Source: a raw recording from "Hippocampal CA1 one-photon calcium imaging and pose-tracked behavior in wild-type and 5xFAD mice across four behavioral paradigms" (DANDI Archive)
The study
The authors imaged dorsal CA1 through a GRIN lens with a head-mounted one-photon miniscope in freely moving mice, in open fields and a contextual fear task. The collection is meant for asking how CA1 cells represent place, movement, objects and context across days, genotypes and treatments.

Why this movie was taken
It is one of many recordings, not chosen for what it shows. Wild-type female F29, 11 months old, explores a round 98 cm arena on day 3 of 3, one day after the NMDA-receptor blocker MK-801 (0.3 mg/kg); no injection today. GCaMP6s brightens as calcium rises in active neurons. Left: fluorescence. Right: local rise above each pixel's 30th percentile, diffuse background removed, black 0 to white +35.6%; field-wide changes show only on the left. The clip lasts 59.43 s, starting 511 s into the session; 178 frames, about 0.34 s apart, each averaging 10, so fast changes are blurred. Pixels 2.53 µm. Video is motion-corrected; compression leaves blocky texture. Behaviour is not shown; auto-scored rearing includes 8.2-11.0, 29.3-37.3 and 39.1-45.3 s. By the wall: 0-7.3, 50.4-51.0 and 54.1-58.6 s.

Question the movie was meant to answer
Which cells change in calcium signal, when and where, as the mouse explores, and does this relate to its position, speed or rearing?

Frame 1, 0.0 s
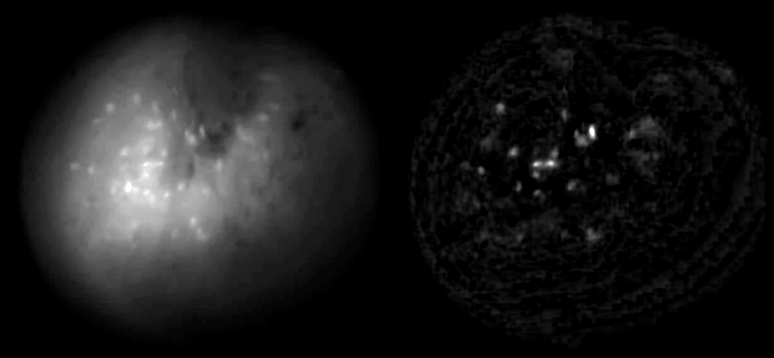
Pyramidal neurons of dorsal CA1 are probably the main source of signal here, seen from above through the GRIN lens as small bright somata over a haze of out-of-focus cells and neuropil. When such a cell fires, especially in a burst, calcium enters through voltage-gated channels and GCaMP6s brightens, then fades over about a second or more, so the signal is a slow, smoothed trace of spiking. In other work, many CA1 cells fire at particular places, and theta-linked drive grows with running. The experiment asks whether these cells follow position, speed or rearing in a mouse given MK-801 the day before; the drug has probably largely cleared, though lasting effects are possible.

At this moment the mouse is by the wall and only a sparse subset is active. The strongest local rises come from a cell beside the dark, probably vascular, region and from an elongated source in the dense cluster, perhaps two neighbouring cells or a soma with a process. The brightest soma in raw fluorescence shows little rise above its own baseline, so its brightness probably reflects strong GCaMP expression or steadily high calcium rather than a new event. One frame cannot link any cell to the wall.

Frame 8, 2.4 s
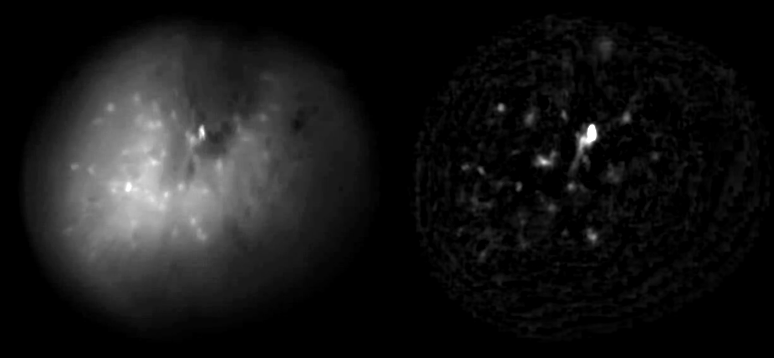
The neuron beside the dark region, already active at the start, fires a strong, brief bout. Its GCaMP signal climbs steeply within about 0.3-0.7 s and is clipped on the display, but raw fluorescence shows that it peaks near 1.0 s and is already falling, by roughly a sixth, at 2.4 s. Dense spiking was therefore probably concentrated in the first second, followed by weaker firing, slow calcium clearance or both.

A thin process leading from the soma brightens at nearly the same time, then fades slightly by 2.4 s. It is probably a dendrite, filled with calcium as spikes back-propagate and open voltage-gated channels. A fainter source touching the soma could be a second cell or a branch.

In the dense cluster, the elongated source fades by 1.3 s and a compact one beside it brightens by 1.7 s, favouring neighbouring cells firing in turn. A small cell across the dark region starts to brighten at 2.4 s.

The mouse stays by the wall without rearing, so neither explains the onset. It averages about 8 cm/s over the first two seconds, so running or exact position might.

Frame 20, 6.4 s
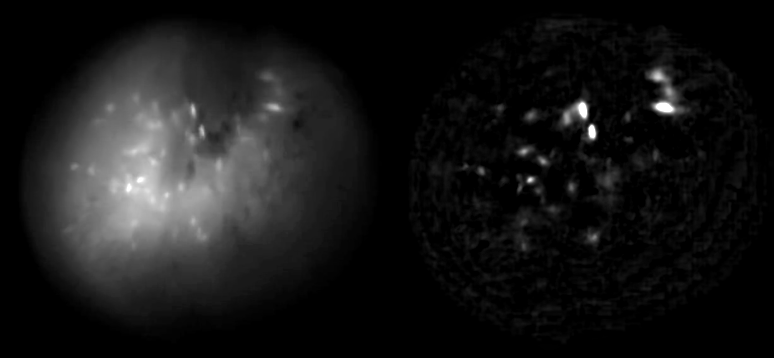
A new set of neurons becomes active almost together between 5.0 and 5.7 s, while the first cell winds down. One soma lights up about 50 µm from that cell, at the edge of the dark region, with a fainter source next to it. On the far side of the dark region, a compact source and a diffuse, curved trail rise together and strengthen by 6.4 s. The trail could be a dendrite or deeper, out-of-focus cells. Shared input, such as overlapping place fields, could recruit these separated cells. The mouse averages 7 cm/s in 4-6 s after 2 cm/s in 2-4 s, so the recruitment comes as it speeds up, which makes a sharp-wave ripple less likely than movement-related drive; 0.34 s averaging cannot resolve their order.

The first cell's process fades by about 4.4 s while its soma stays clipped, yet in raw fluorescence it has lost more than half its peak by 6.4 s. Thin dendrites generally clear calcium faster than somata, and firing has probably slowed.

In the dense cluster, one cell peaks near 4.4-4.7 s and fades as others rise. The mouse remains by the wall without rearing, so neither state alone explains the switch.

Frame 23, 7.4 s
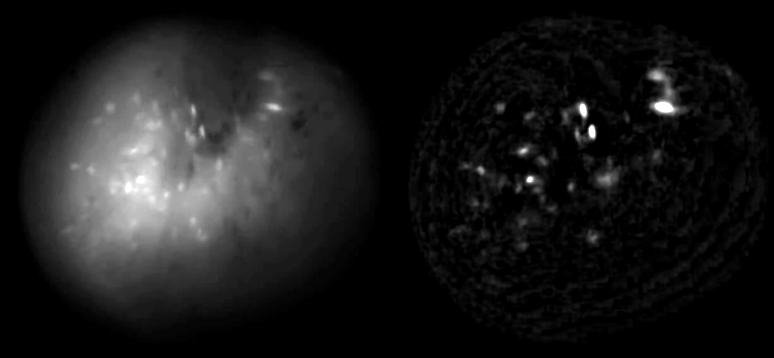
Diffuse fluorescence now rises across the whole field. Raw fluorescence brightens from about 7.1 s and is higher still at 7.4 s, around the dense cluster and, in proportion, at least as much on the dim far side. The rise probably includes summed activity in neuropil and out-of-focus neurons, as synaptic input drives many dendrites and axons together. A change in blood volume or a slight focal shift could also contribute, and such a widespread rise cannot exclude them.

A smaller set of cells stands out above this rise. One compact cell in the dense cluster strengthens by 7.4 s, and a diffuse patch below the dark region appears by 6.7 s and persists, probably deeper cells or neuropil. On the far side of the dark region, the strong source reaches its raw peak near 7.1 s, so it has probably been firing until now, while the curved trail has begun to decline. The faint source beside the recently recruited soma fades by 7.4 s.

The mouse leaves the wall at about 7.3 s, but the background starts rising slightly earlier and before the rear at 8.2 s. The mouse averages about 8 cm/s at this time, so movement-related drive fits better than either event.

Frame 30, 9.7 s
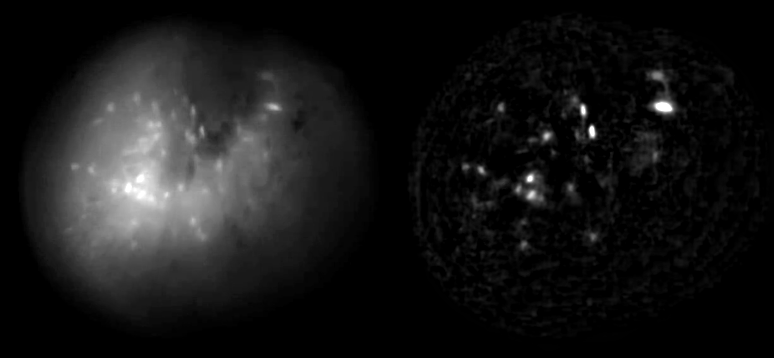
A new group of neurons becomes active around the start of the rear at 8.2 s. Between 8.1 and 8.7 s, a cell between the dense cluster and the dark region brightens, as does a soma just below the cluster's already active compact cell. The first peaks near 9.1 s and then dims, suggesting a short burst followed by calcium clearance. The cluster soma stays high through 9.7 s, so its firing probably continues. Another cell in the upper cluster fades over the same period. The timing fits rearing, but the mouse also drops from about 8 to 1 cm/s here, so stopping or place could equally recruit these cells.

The field-wide signal falls by 9.7 s while the mouse is still rearing, so it does not simply track the rear; the fall fits the drop in speed better. The diffuse patch below the dark region also fades, and a fainter one appears farther to its side by 9.1 s, probably from different deep cells or neuropil.

The first cell beside the dark region fades slowly. The strong source across it stays clipped on the display, but in raw fluorescence it has passed its peak of about 7.1 s and declines gently, so renewed firing is not evident.

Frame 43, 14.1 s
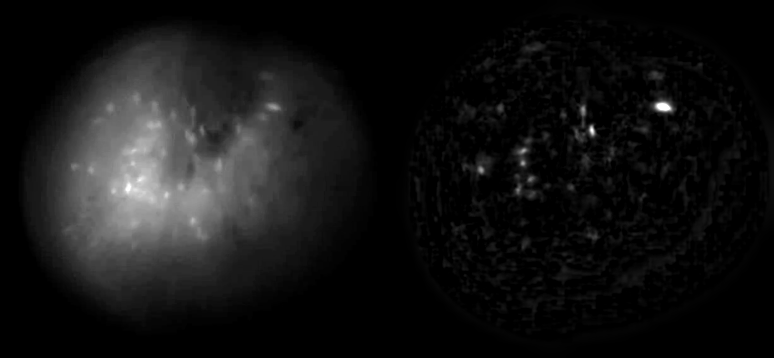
Activity in the dense cluster revives between two rears, then passes to another set of neurons during the second. After the first rear ends at 11.0 s, the cluster soma recruited at its onset and the cell between the cluster and the dark region both brighten again from about 11.1 s, peaking near 11.8 s, and the background rises with them. The mouse is scored as rearing again from 11.8 s, but both cells start fading soon after 12.1 s and continue to fall while it is up. Their calcium therefore rises before the second rear and declines during it, so they do not simply report the raised posture, although slow GCaMP6s decay blurs the match.

As these cells quieten, one neuron at the cluster's upper edge brightens by 12.8 s and another just above it by 13.1-13.4 s. The mouse averages only 2 cm/s, so successive place fields crossed at speed are a weaker explanation than local head movement, posture or other inputs.

The field-wide signal falls by 14.1 s, probably as neuropil and deep-cell activity subsides. The pair beside the dark region declines. The strong source across it stays clipped, but its raw signal has lost about a third since its peak without any new rise, so it is probably decaying rather than responding to either rear.

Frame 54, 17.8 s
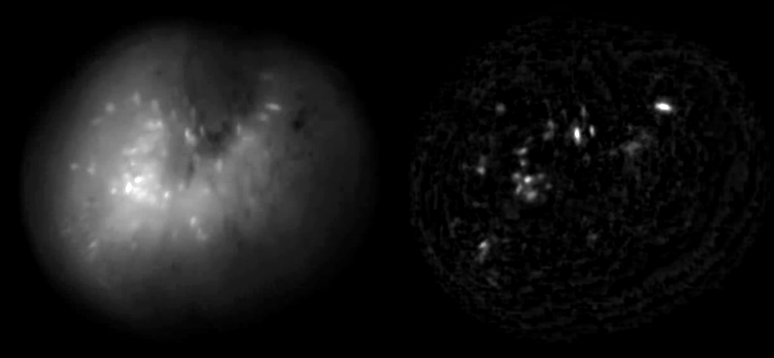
A fresh wave of CA1 activity builds while the mouse is neither rearing nor by the wall, so neither state is needed to recruit these cells. A cell at the field's edge below the dense cluster brightens by 14.8 s, then a cluster soma by 15.4 s. That soma stays high for about two seconds, probably through repeated spiking, as weaker neighbours join it. Some of their signal could be its scattered light, but the lower neighbour strengthens by 17.8 s as the soma dims, which favours separate cells.

Beside the dark region, a soma switches on abruptly between 16.8 and 17.1 s. It lies about 35 µm from the first cell, whose own fading signal is still visible next to it, so this is a different neuron, probably the faint source that touched the first cell at the start. The two neighbours therefore need not share a place field.

Background calcium also climbs again, and a diffuse patch across the dark region appears by 17.5-17.8 s. The mouse averages only 1-2 cm/s, so this rise needs neither rearing, leaving the wall nor fast running. The strong source across the dark region has lost more than half its peak signal in raw fluorescence, so its long event is well into decline.

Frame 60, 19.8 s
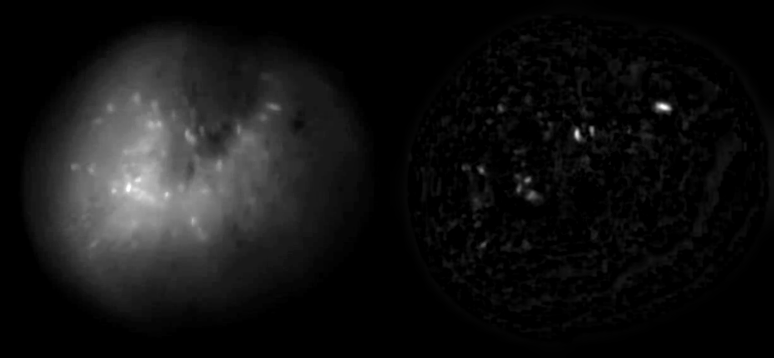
The wave of CA1 activity subsides, with few new cells recruited to replace those falling quiet. The edge cell below the dense cluster fades steadily, and the cluster soma that led the wave keeps dimming. Its lower neighbour holds its signal longer, becoming the more prominent of the two by about 18.5 s, which further supports separate cells firing in sequence. The decline over about two seconds would fit reduced spiking followed by calcium extrusion and slow GCaMP6s decay.

Across the dark region, the diffuse patch strengthens until about 18.5-18.8 s, then is nearly gone by 19.8 s. Deeper cells or neuropil there therefore peak after the cluster soma, so the wave is not one uniform rise. Background calcium also falls across the field.

The soma beside the dark region dims gradually after its abrupt onset. The strong source across it still reaches the top of the display, but its raw signal is now well under half its peak and keeps falling smoothly, as expected of slow decay without renewed bursts. The mouse neither rears nor visits the wall and was already moving at only 1-2 cm/s, so this decline needs none of these to change; other inputs or a place field remain possible.

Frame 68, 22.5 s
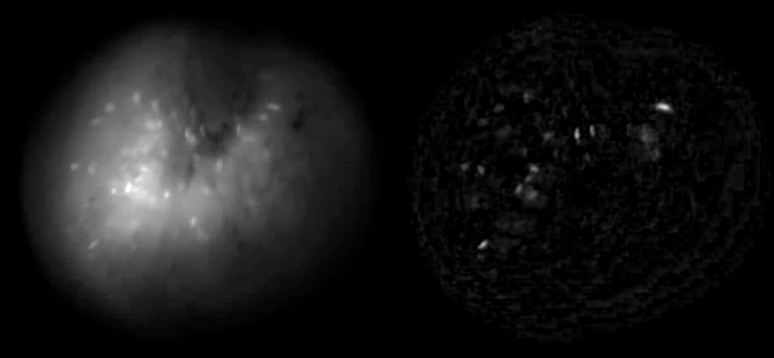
Another wave of CA1 activity builds, starting with a few cells before spreading into the background. The edge cell below the dense cluster starts brightening again by 20.1 s, so it has probably resumed firing after its earlier fade. An upper cluster soma switches on by 20.5-20.8 s as its lower neighbour loses signal, and a weaker cell in the upper field joins at 21.5 s.

Diffuse fluorescence then climbs across the whole field from about 21.8 s, and the patch across the dark region reappears by 22.5 s. In the previous wave, too, the edge cell led and this patch came late. Shared circuit drive or a repeated behaviour could produce that order, but two examples may be coincidence.

The mouse is scored as rearing from 21.2 s, after the first cells have switched on but just before the background rises. It also begins to move faster, from about 2 cm/s to 7 cm/s on average after 22 s, so either could contribute to the background and neither started the wave.

The soma beside the dark region keeps fading, and the strong source across it continues its smooth decline, so no renewed firing is evident there.

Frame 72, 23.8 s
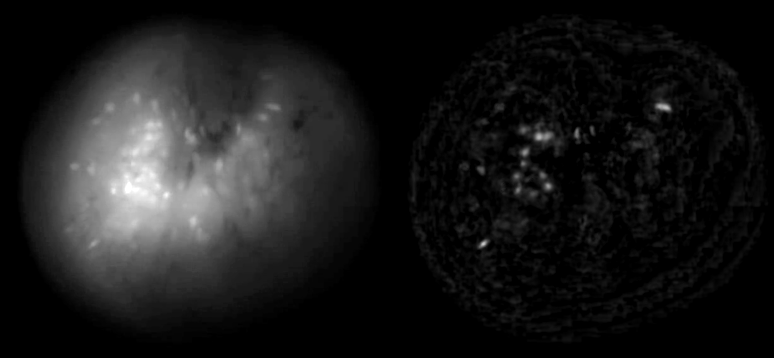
The wave grows into a near-synchronous recruitment of many CA1 neurons, the broadest so far. It comes in two steps: by 23.2 s, two cells in the band above the dense cluster brighten as cluster cells strengthen. After little change at 23.5 s, several more somata in the cluster and upper band rise together by 23.8 s, standing out above their surroundings. Beneath them, diffuse fluorescence has been rising across the whole field since about 21.8 s, with a larger fractional change on the dim far side than in the cluster. The local somata point to shared excitatory input, but the diffuse rise could combine neuropil calcium with focal or blood-volume change.

The mouse averages about 7 cm/s in this interval, its fastest since 8 s, so movement-related drive is a likelier explanation than a ripple-like burst during a pause. It is also scored as rearing until 22.8 s and again from 23.5 s, so posture could contribute too; 0.34 s averaging cannot separate them.

The edge cell stays bright, so its firing probably continues, but the patch across the dark region fades before the cluster peaks. In the previous wave it peaked after the leading cluster soma, so the repeated order suggested earlier is weakened. The pair beside the dark region also dims.

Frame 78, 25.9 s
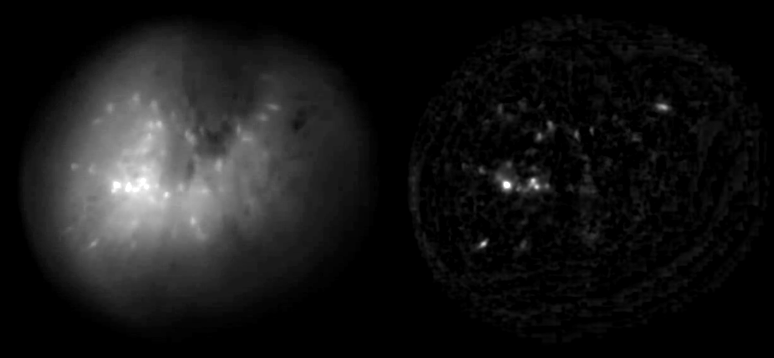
The broad co-activation breaks up, and CA1 activity narrows to a few sustained cells. The leading soma in the upper band peaks near 24.2 s and then fades gradually, as do most cluster cells recruited with it, consistent with reduced spiking and slow GCaMP6s decay. A neighbour in that band brightens only by 24.5-24.8 s, so recruitment continues cell by cell after the shared rise.

One soma at the outer side of the dense cluster switches on by 24.8 s, climbs steeply until about 25.5 s and stays high, probably through repeated bursts. The diffuse signal beside it could be its dendrites, deeper cells or scattered light. Farther along the cluster, one cell fades as its neighbours strengthen.

Diffuse signal below the dark region peaks around 24.2-24.8 s, after the broad recruitment, then weakens. The edge cell dips and recovers by 25.9 s, suggesting renewed firing. The field-wide background also peaks near 24.2-24.5 s and falls as the rear ends at 24.5 s and mean speed drops from 7 to 4 cm/s. The handover to the outer soma comes just as the mouse lowers itself and slows; one example cannot separate these from a new place input.

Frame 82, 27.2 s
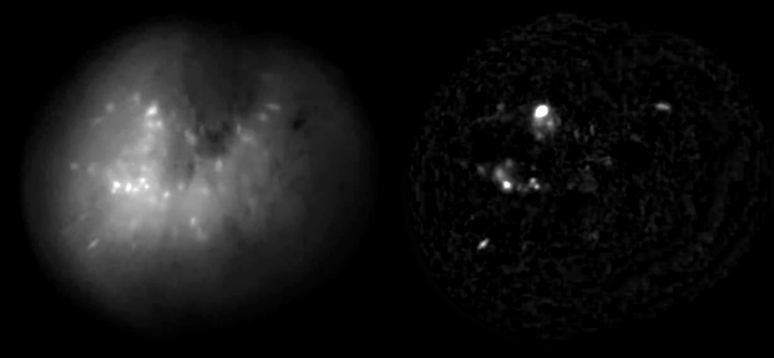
A single CA1 neuron at the top of the upper band begins a strong bout as the mouse starts to rear, while the wider population quietens. Its GCaMP signal appears by 26.5 s, clips by 26.9 s and is still spreading at 27.2 s, and the soma also stands out and is still rising in raw fluorescence, so repeated spikes or bursts are likely. A diffuse glow beneath it rises at the same time, probably from its dendrites, scattered light or deeper cells; the two weak sources within the glow were already present, so they are probably neighbours.

In the dense cluster, the outer soma slowly dims while the curved, diffuse signal beside it strengthens. These opposite changes argue against scattered light from that soma and favour deeper cells or separate processes. Background calcium around the cluster falls, and the source across the dark region continues its long, smooth fade.

The rear is scored from 26.6 s, within one frame of the neuron's onset, and the mouse averages only about 1 cm/s. Rearing or the place where it happens could therefore drive this cell, and fast running cannot. It was silent in earlier rears, so posture alone is not enough.

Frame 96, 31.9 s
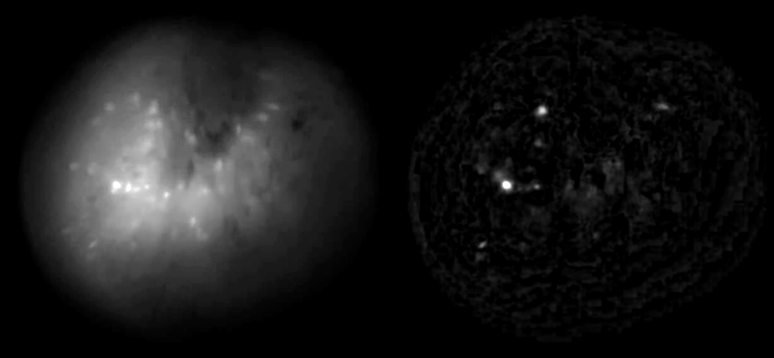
The upper-band neuron's bout winds down while the outer cluster soma fires again, so activity passes between single cells as one rear ends at 28.7 s and another begins at 29.3 s. In raw fluorescence the upper soma peaks at about 27.9 s, during the first of these rears, then declines over several seconds. GCaMP6s itself releases calcium faster than that, so some spiking or slow clearance probably continues. The glow beneath it is nearly gone by 28.9 s, which favours dendrites or deeper cells over scattered light, although soma clipping limits that comparison.

The outer cluster soma dims until about 30.2 s, then strengthens by 31.2 s and further by 31.9 s as its curved neighbour fades, more evidence that they are separate sources. A small cell on the far side of the dark region flashes on at 29.9-30.2 s and fades by 31.9 s. The edge cell and inner cluster cells quieten.

Background fluorescence climbs from about 30.2 s, with diffuse signal below the dark region later. This is about a second after rear onset and coincides with a rise in mean speed from 1 to 4 cm/s, so movement fits better than posture, although auto-scored rearing continues.

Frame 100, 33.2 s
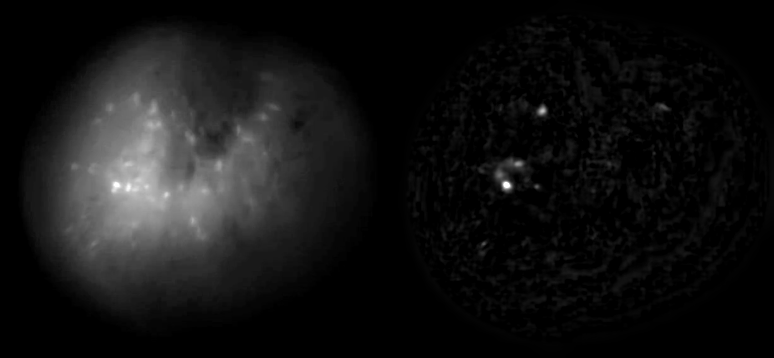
A new neuron joins just above the outer cluster soma while the rest of the population quietens. Its compact GCaMP signal appears between 32.9 and 33.2 s, in raw fluorescence too, so a short burst or the start of a longer bout is likely. The curved, diffuse signal beside the outer soma had already strengthened by 32.6 s and by 33.2 s bends toward the new cell. That lead favours deeper cells or separate processes that became active first, though the arc could include dendrites of the new neuron. The outer soma stays bright throughout, so its firing probably continues.

Background calcium falls, and the diffuse signal below the dark region is nearly gone by 32.6 s, suggesting that the broader drive was brief. The edge cell, the upper-band neuron and the source across the dark region also weaken. The mouse is rearing throughout, so the posture alone explains neither the recruitment nor the decline; small head movements or other inputs might.

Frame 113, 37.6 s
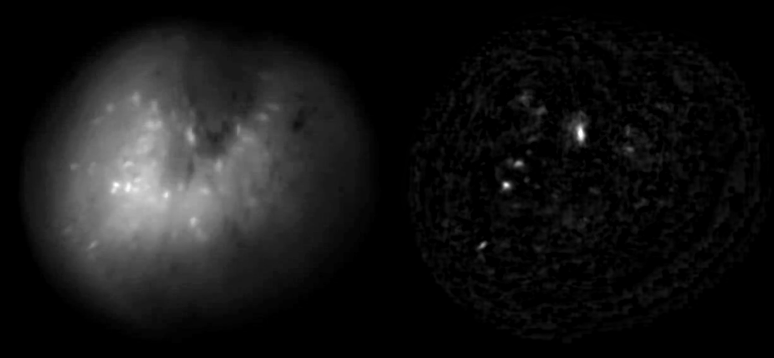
A neuron beside the dark region switches on as the long rear ends at 37.3 s. Its GCaMP signal is absent at 37.3 s but strong by 37.6 s, in raw fluorescence too, so a burst of spikes is likely. Its elongated signal could be a soma with a proximal dendrite or two touching cells. It lies about 30 µm from the cell active at the start and only about 9 µm from the one that switched on at 17.1 s, so it is probably that second neuron or one touching it, not the first. That site was active at 17.1 s without a rear or wall visit, so lowering the body is not a necessary trigger.

The cell recruited at 33.2 s peaks near 33.9 s and again, higher, near 35.6 s before fading, so it probably fired two bursts in one rear. The outer cluster soma fades slowly, and the upper-band neuron declines to a weak glow. The edge cell strengthens by 34.6 s, mid-rear, and remains active.

Background fluorescence climbs from about 36.3 s across the field, with diffuse upper-band signal, before the rear ends and as mean speed rises from 2 to 4 cm/s, so movement could be part of the shared drive.

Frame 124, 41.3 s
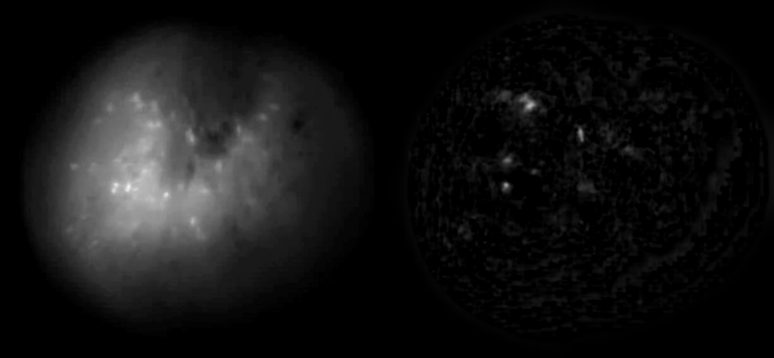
A local group of neurons in the upper band becomes active after the rear that starts at 39.1 s, while cells recruited earlier quieten. Its calcium signal is faint and diffuse at 40.0 s, gathers by 40.6 s and has a compact bright core by 41.3 s. This gradual build-up suggests a few neighbours or deeper cells joining in, with one soma probably firing most. It lags rear onset by about a second, and nothing broad happens at the onset itself, so a fixed rearing response looks less likely. Mean speed stays near 3 cm/s, so running is not an obvious cause either.

The cell beside the dark region loses its surrounding glow by 38.9 s and then dims slowly, too slowly for GCaMP6s decay alone, so weak firing or slow clearance probably continues. The outer cluster soma also declines but persists from one rear into the next. The cell recruited at 33.2 s is nearly gone by 40.6 s; the source appearing at 41.3 s lies slightly to its side, so it is probably a different neighbour. The edge cell falls silent by 40.0 s, and background fluorescence drops by 41.3 s, suggesting that broader drive has eased.

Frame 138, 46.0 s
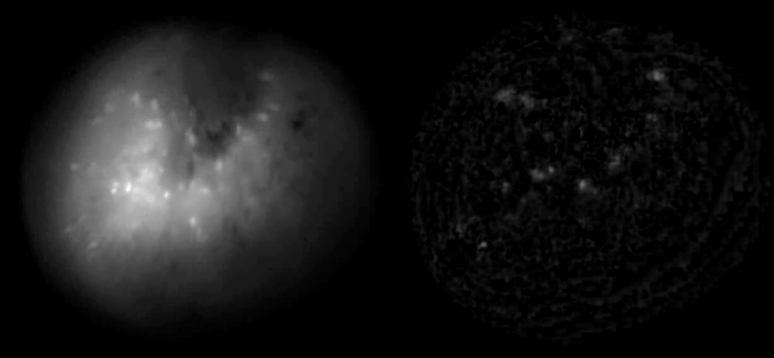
CA1 activity passes from the upper band to a single neuron on the inner side of the dense cluster, then spreads again around the end of the rear at 45.3 s. The upper-band core fades from 42.0 s, leaving a weak diffuse glow, so its strongest firing was brief; the outer cluster soma and the cell beside the dark region also subside. The inner neuron appears faintly at 43.0 s, is compact and bright at 43.6-44.3 s, then dims, consistent with a short bout of spikes within the rear.

At 44.6 s, while the mouse is still rearing, a compact source brightens below the dark region together with a weaker one toward its far side. By 45.7-46.0 s another source farther across brightens, at the site of the curved trail seen at 6.4 s, and the edge cell's site brightens too, while raw fluorescence climbs across the field. Background also rose around the end of the first rear and of the long rear at 37.3 s, but not after those ending at 14.2, 24.5 or 28.7 s, so lowering the body is only a possible trigger. Mean speed stays near 2 cm/s, so faster running is an unlikely one; new place input could also recruit these scattered cells.

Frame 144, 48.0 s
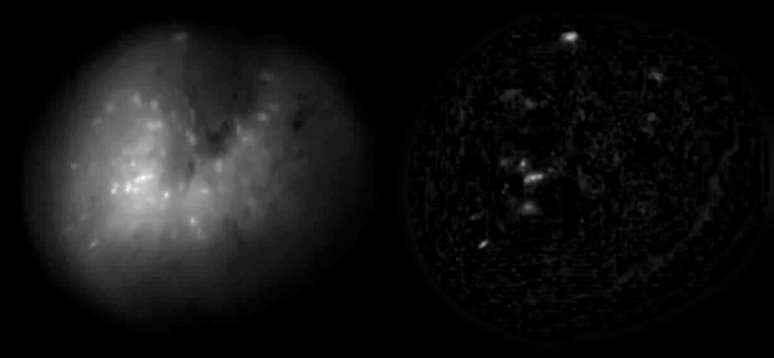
Two well-separated CA1 neurons switch on almost together about a second after the rear ends. Between 46.0 and 46.3 s, one at the field's margin near the outer end of the dark region and one on the inner side of the dense cluster brighten abruptly. The cluster neuron stays high through 48.0 s, so repeated spiking is likely, while the margin cell peaks near 46.7 s and has dimmed by about a quarter. Shared input or overlapping place fields could recruit them together, but 0.34 s averaging leaves their order unresolved.

The compact source below the dark region fades as they start, the diffuse upper-band signal weakens more slowly, and background calcium falls around the cluster. The spread at 46.0 s was therefore brief, and these two bouts outlast it.

By 48.0 s the cluster recruits a soma just above the active one and a broader source below it, perhaps a deeper cell. The edge cell, nearly silent after 46.0 s, returns at 47.7 s and strengthens; this time it follows the cluster soma, further weakening any fixed order. The mouse neither rears nor visits the wall and averages a steady 2 cm/s, so position or another input is a likelier driver than a change in speed.

